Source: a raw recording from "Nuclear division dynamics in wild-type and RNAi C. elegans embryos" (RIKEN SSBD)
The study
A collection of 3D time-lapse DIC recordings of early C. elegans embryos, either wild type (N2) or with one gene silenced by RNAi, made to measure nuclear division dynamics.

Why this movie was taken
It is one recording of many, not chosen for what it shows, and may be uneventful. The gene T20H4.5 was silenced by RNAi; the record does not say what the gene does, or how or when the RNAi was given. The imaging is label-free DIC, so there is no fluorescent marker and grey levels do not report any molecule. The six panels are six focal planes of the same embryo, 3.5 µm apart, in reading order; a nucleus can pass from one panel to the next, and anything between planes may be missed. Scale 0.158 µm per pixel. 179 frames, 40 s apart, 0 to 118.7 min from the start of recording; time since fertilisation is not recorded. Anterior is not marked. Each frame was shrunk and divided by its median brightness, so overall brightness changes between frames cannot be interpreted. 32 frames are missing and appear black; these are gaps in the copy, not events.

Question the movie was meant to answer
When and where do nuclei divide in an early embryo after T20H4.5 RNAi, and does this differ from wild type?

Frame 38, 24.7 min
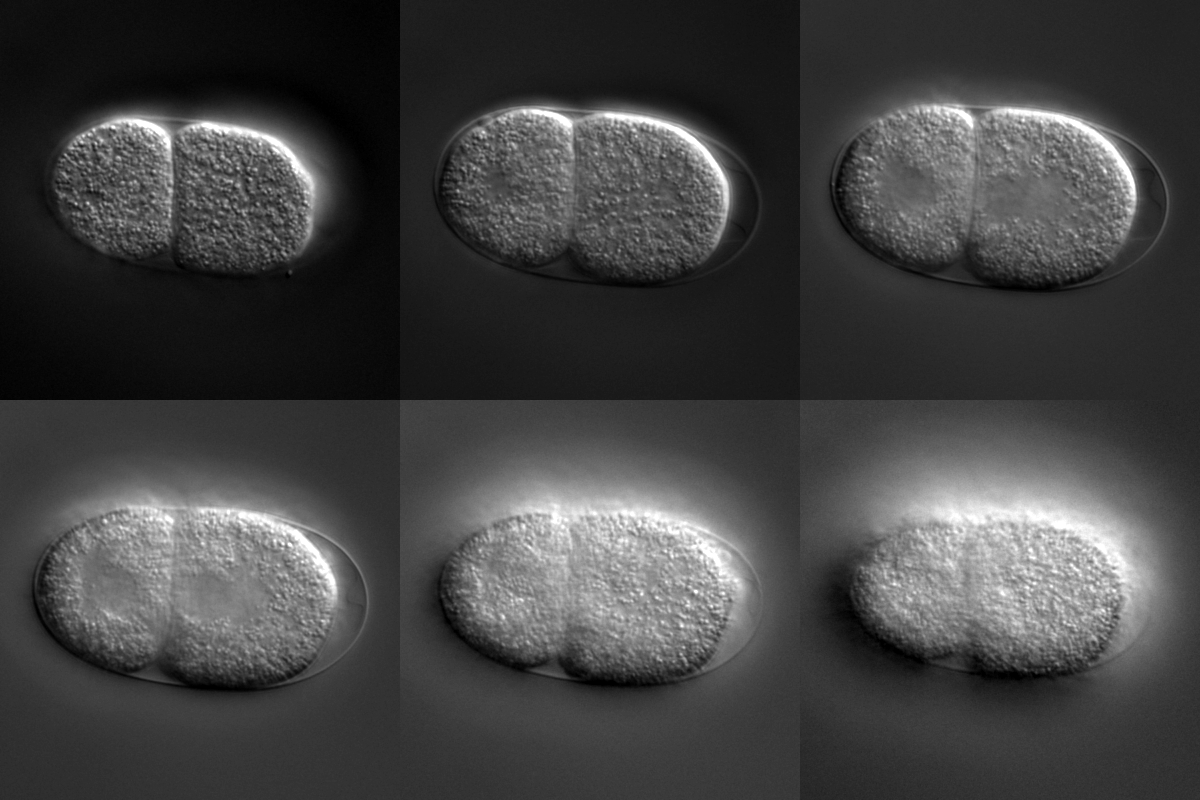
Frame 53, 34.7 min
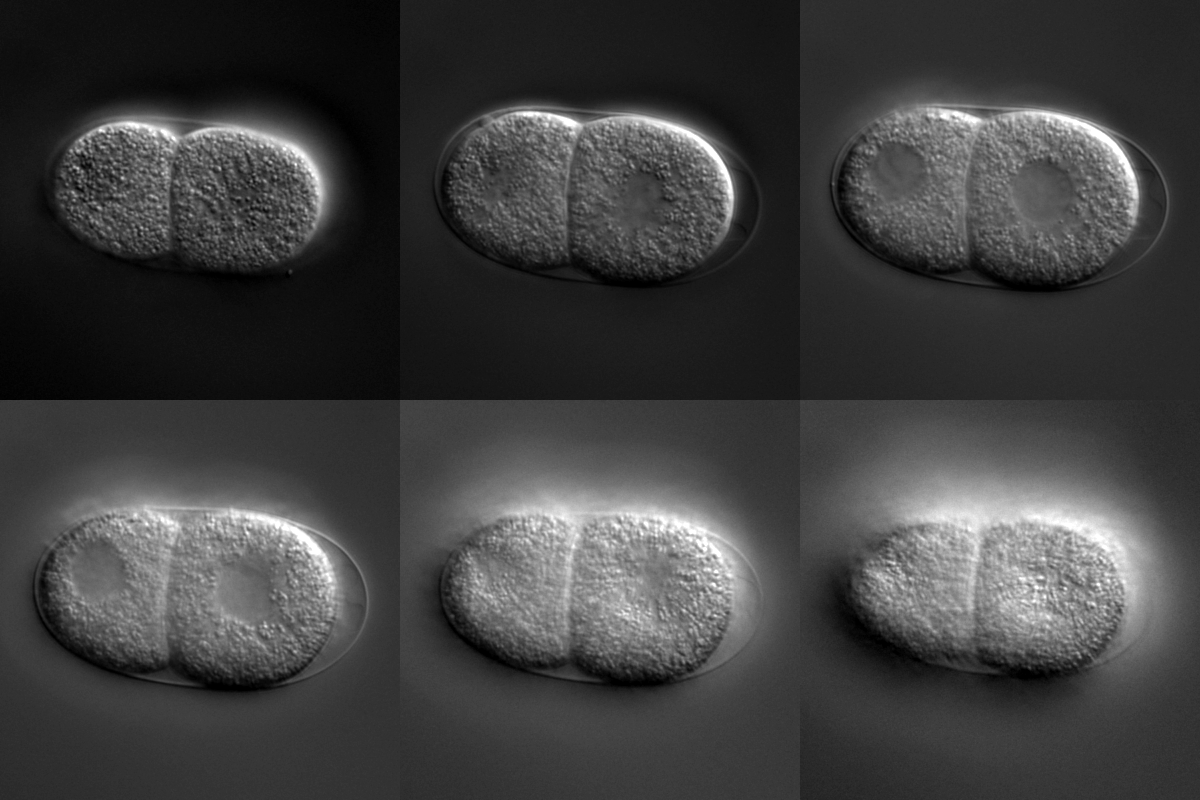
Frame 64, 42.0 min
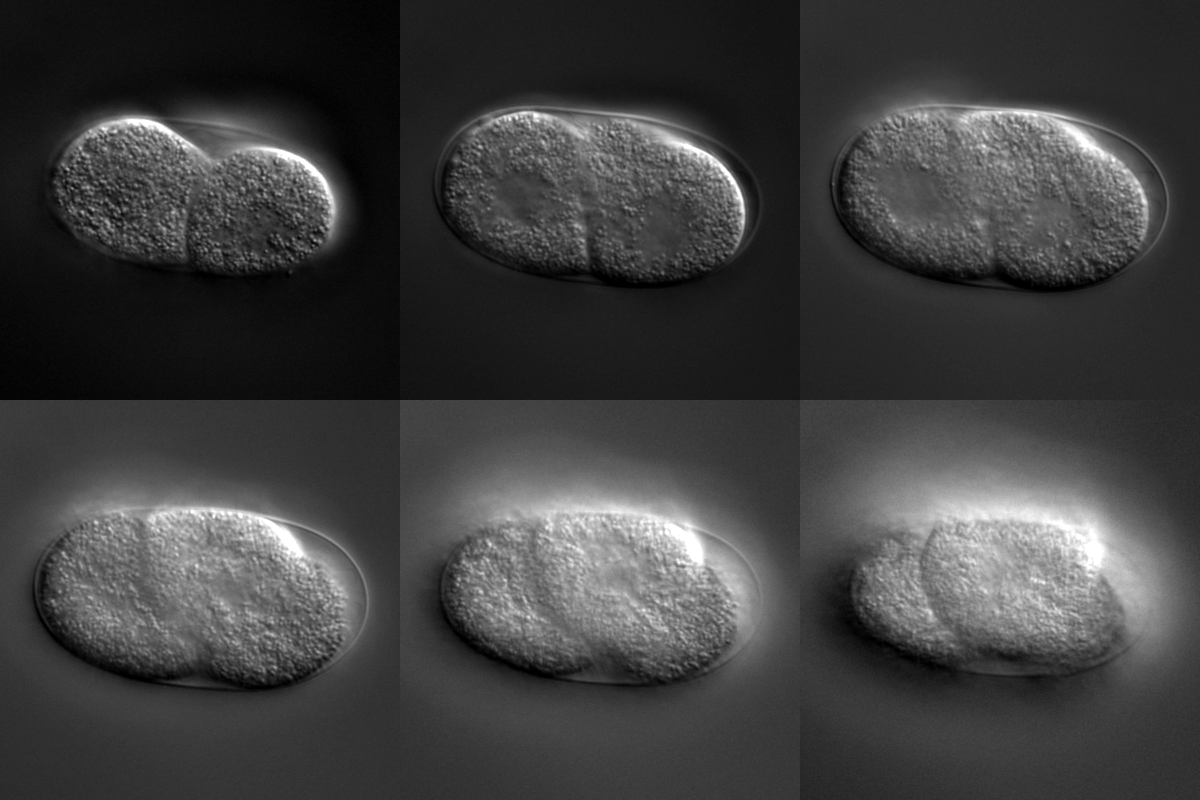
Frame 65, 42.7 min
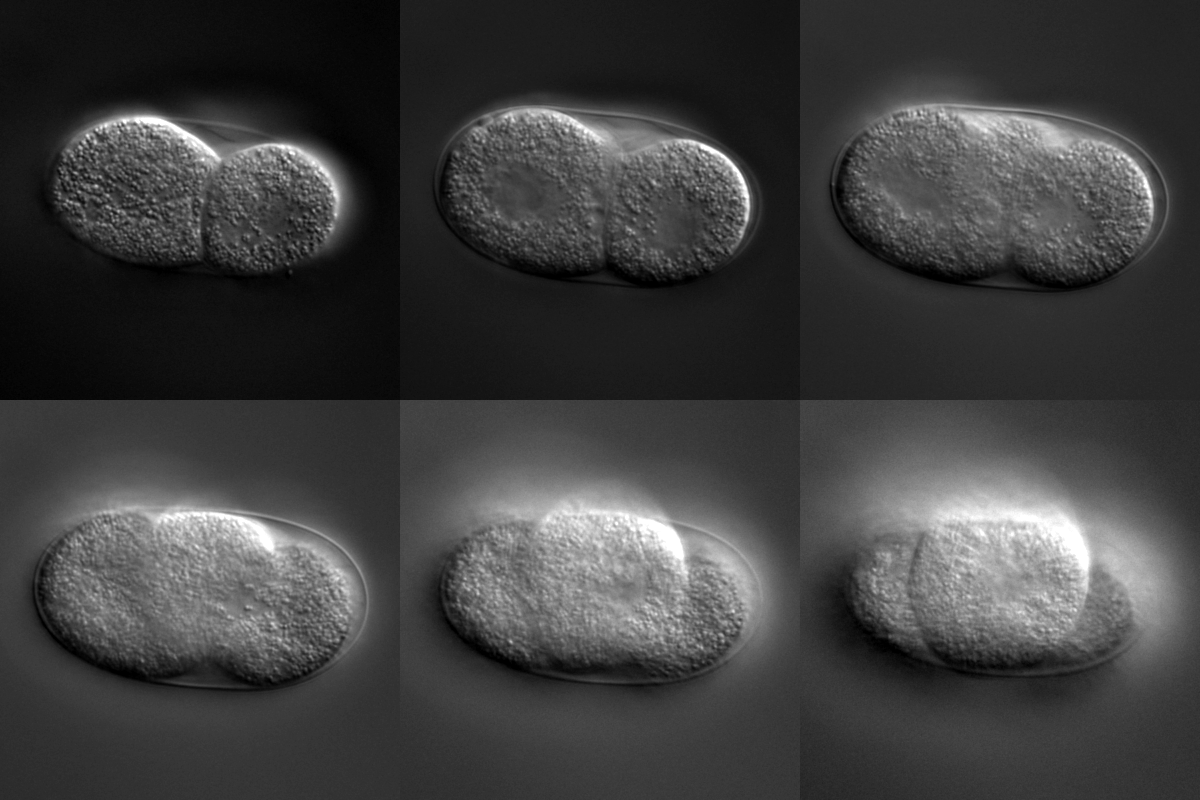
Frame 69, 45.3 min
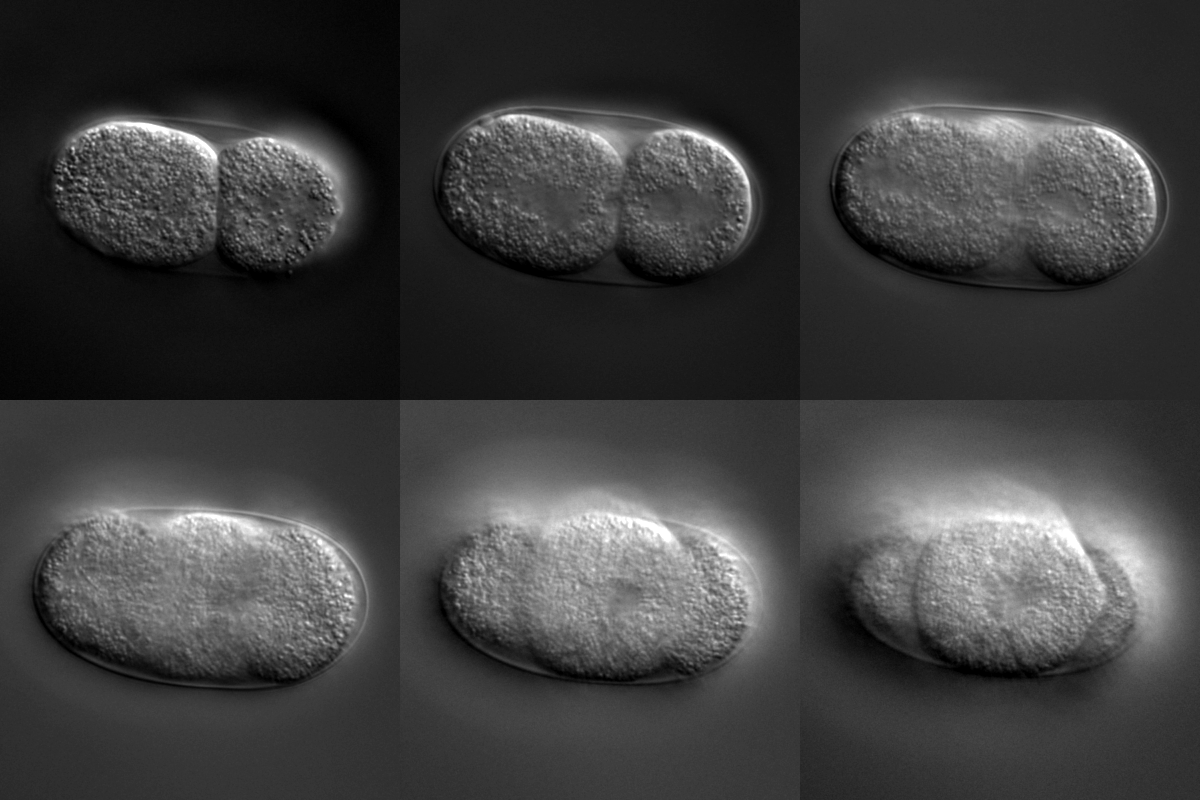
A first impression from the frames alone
The stretch of the cell cycle is not constant: it grows from under 2-fold to more than 2-fold by the third AB cycle. Seen and timed in the notes: successive AB-lineage furrows came about 25, 25 and 33-36 min apart, against 13-14, 14-15 and 14-16 min in four wild-type embryos of the collection. Pronuclear centration to first furrow was about 11 min against about 7 min in one wild type. The ratio therefore goes roughly 1.6, 1.8, 1.7, then 2.2-2.4. Inference: a constant low temperature should stretch all cycles by a similar factor, so late worsening points to something depleting or accumulating. Candidates are a draining maternal energy or nucleotide pool after loss of complex I subunit NDUFS8, photodamage, hypoxia under the coverslip, or a temperature drift. A second RNAi embryo (about 21, 21, 24 min) is slower than wild type but milder and rises less, which could be a weaker dose. The third-round furrows began in a recording gap, so the last ratio is uncertain by a few minutes.

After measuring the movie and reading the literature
One slowed worm embryo slows further, its sibling doesn't
After silencing a mitochondrial gene, one worm embryo divided about 1.75 times slower than normal and then about 2 to 2.3 times slower in its third round, but the only other embryo with the same gene silenced stayed about 1.5 times slower throughout, so worsening (1 of 2 embryos) is not shown to be an effect of the gene.

The replicate speaks first: of two T20H4.5 RNAi embryos, both divide slowly, but only one slows further. No temperature record, same-day control or metabolic readout exists, so no cause can be tested here.

A C. elegans embryo divides its AB lineage at nearly regular intervals that lengthen slightly. Four wild-type recordings gave about 13.3, 14.2 and 15.1 min, and about 17.5 in the fourth round.

The main embryo formed furrows at 17.3, 42.0, 66.7 and 100-102 min, intervals of 24.7, 24.7 and 33.3-35.3 min, or about 1.85, 1.75 and 2.2-2.35 times wild type. An automatic measure of image change agrees on the last two intervals. A second landmark, loss of the smooth nuclear zone, tempers this. It gives about 25.5 then 31.3 min, against 14.7 then 15.7 in two wild types, so about 1.74 then 2.0. The third interval over the second is 1.35-1.43 by furrows and about 1.22 by nuclei; wild types give 1.01-1.10. The rise survives, smaller and less certain, as one step after two equal cycles. Missing frames 152-154 blur the furrow time but not the two earlier nuclear times. Median normalisation cannot delay a division.

The second RNAi embryo took 21.3, 21.3, 22.7 and 25.4 min, about 1.6, 1.5, 1.5 and 1.45 times wild type; nuclei give 21.4 then about 21.6. It lengthens as wild type does, one round beyond what the main movie shows. Slowness is in two of two RNAi embryos and none of four wild types; worsening is in one of two.

I infer that the slower embryo declined for a reason of its own: stronger knock-down, poor health or local conditions. RNAi of this complex I gene kills only part of a brood, so uneven severity is expected. Cooling remains open, since wild types date from 2003 and RNAi embryos from 2004. Exhaustion of a maternal store is possible only as a dose threshold.

The source paper was not found. In print, slowing by temperature or mutation is said to keep relative timings, as in the second embryo. The nearest opened result is ima-3 RNAi, which makes AB cycles lengthen more steeply. What is new is one step in one embryo. More T20H4.5 embryos at a controlled temperature, asking whether only the slowest worsen, would decide whether it matters.

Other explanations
(1) Threshold exhaustion of a maternal energy or nucleotide store after complex I loss. For: the slower embryo worsens. Against: 1 of 2, sibling flat, no readout. About 0.1.
(2) Temperature drift in this recording (part of the 0.7). For: no temperature is recorded, and the file names date the wild types to 2003 and the RNAi movies to September 2004. Against: the embryo with the same date is flat, though perhaps filmed at another hour.
(3) Photodamage or hypoxia (part of the 0.7). Against: four wild types and the sibling had the same 40 s, six-plane, two-hour format without it. A sensitised embryo remains possible.
(4) Steeper size-dependent lengthening, as after ima-3 RNAi. For: similar form. Against: reported as gradual; here flat then a jump, and the sibling follows the wild-type slope. About 0.08.
(5) Scoring error. The rise falls from 1.35-1.43 to about 1.22 (round 3/round 2) with the second landmark, so part of the furrow figure may be timing error or a longer last mitosis. That the rise is wholly error: about 0.12.

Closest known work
Nearest: PMC4309120 (opened, passages). Wild-type AB cycles lengthen as cells shrink (power 0.27); ima-3 RNAi makes this steeper (0.39, three embryos). Same: an RNAi whose stretch grows with round. Differs: small embryos, another gene, gradual change. Left as new: only a one-embryo step after T20H4.5 RNAi.
PMC4501849 (opened, passages): cites work that slowing by temperature or mutation is global and keeps relative timings. The sibling fits this; main departs from it.
PMC4463008 (opened, passages): T20H4.5 silenced as a complex I subunit gene, partial embryonic lethality rescued by yeast Ndi1; its gene list orders NDUFS6 and NDUFS8 ambiguously. No division timing in the passages read.
PMC5058509 (opened, passages): hydroxyurea delay differs between P0, AB and P1 and is larger in P0 than P1; warns that earlier problems carry into later cycles. A drug stress, not this gene.

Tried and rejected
Steady growth of the stretch: rejected (24.7, 24.7 min). Missing-frame artefact as full cause: rejected, since granddaughter nuclei at 96.0 and 97.3 min are lost before the gap of frames 152-154, but the furrow time keeps a 2 min uncertainty. Exact repeated frames among neighbours: none. Normalisation and shrinking change brightness and detail, not frame order, so they cannot make a division late; planes 3.5 um apart can shift a landmark by a frame or so. A constant 40 s interval is taken from the record and was not checked independently. EMS-to-MS: abandoned, identity uncertain. A check returned nothing; pictures in checks were not shown and nothing rests on them, so 030304_01 was not scored frame by frame by eye.

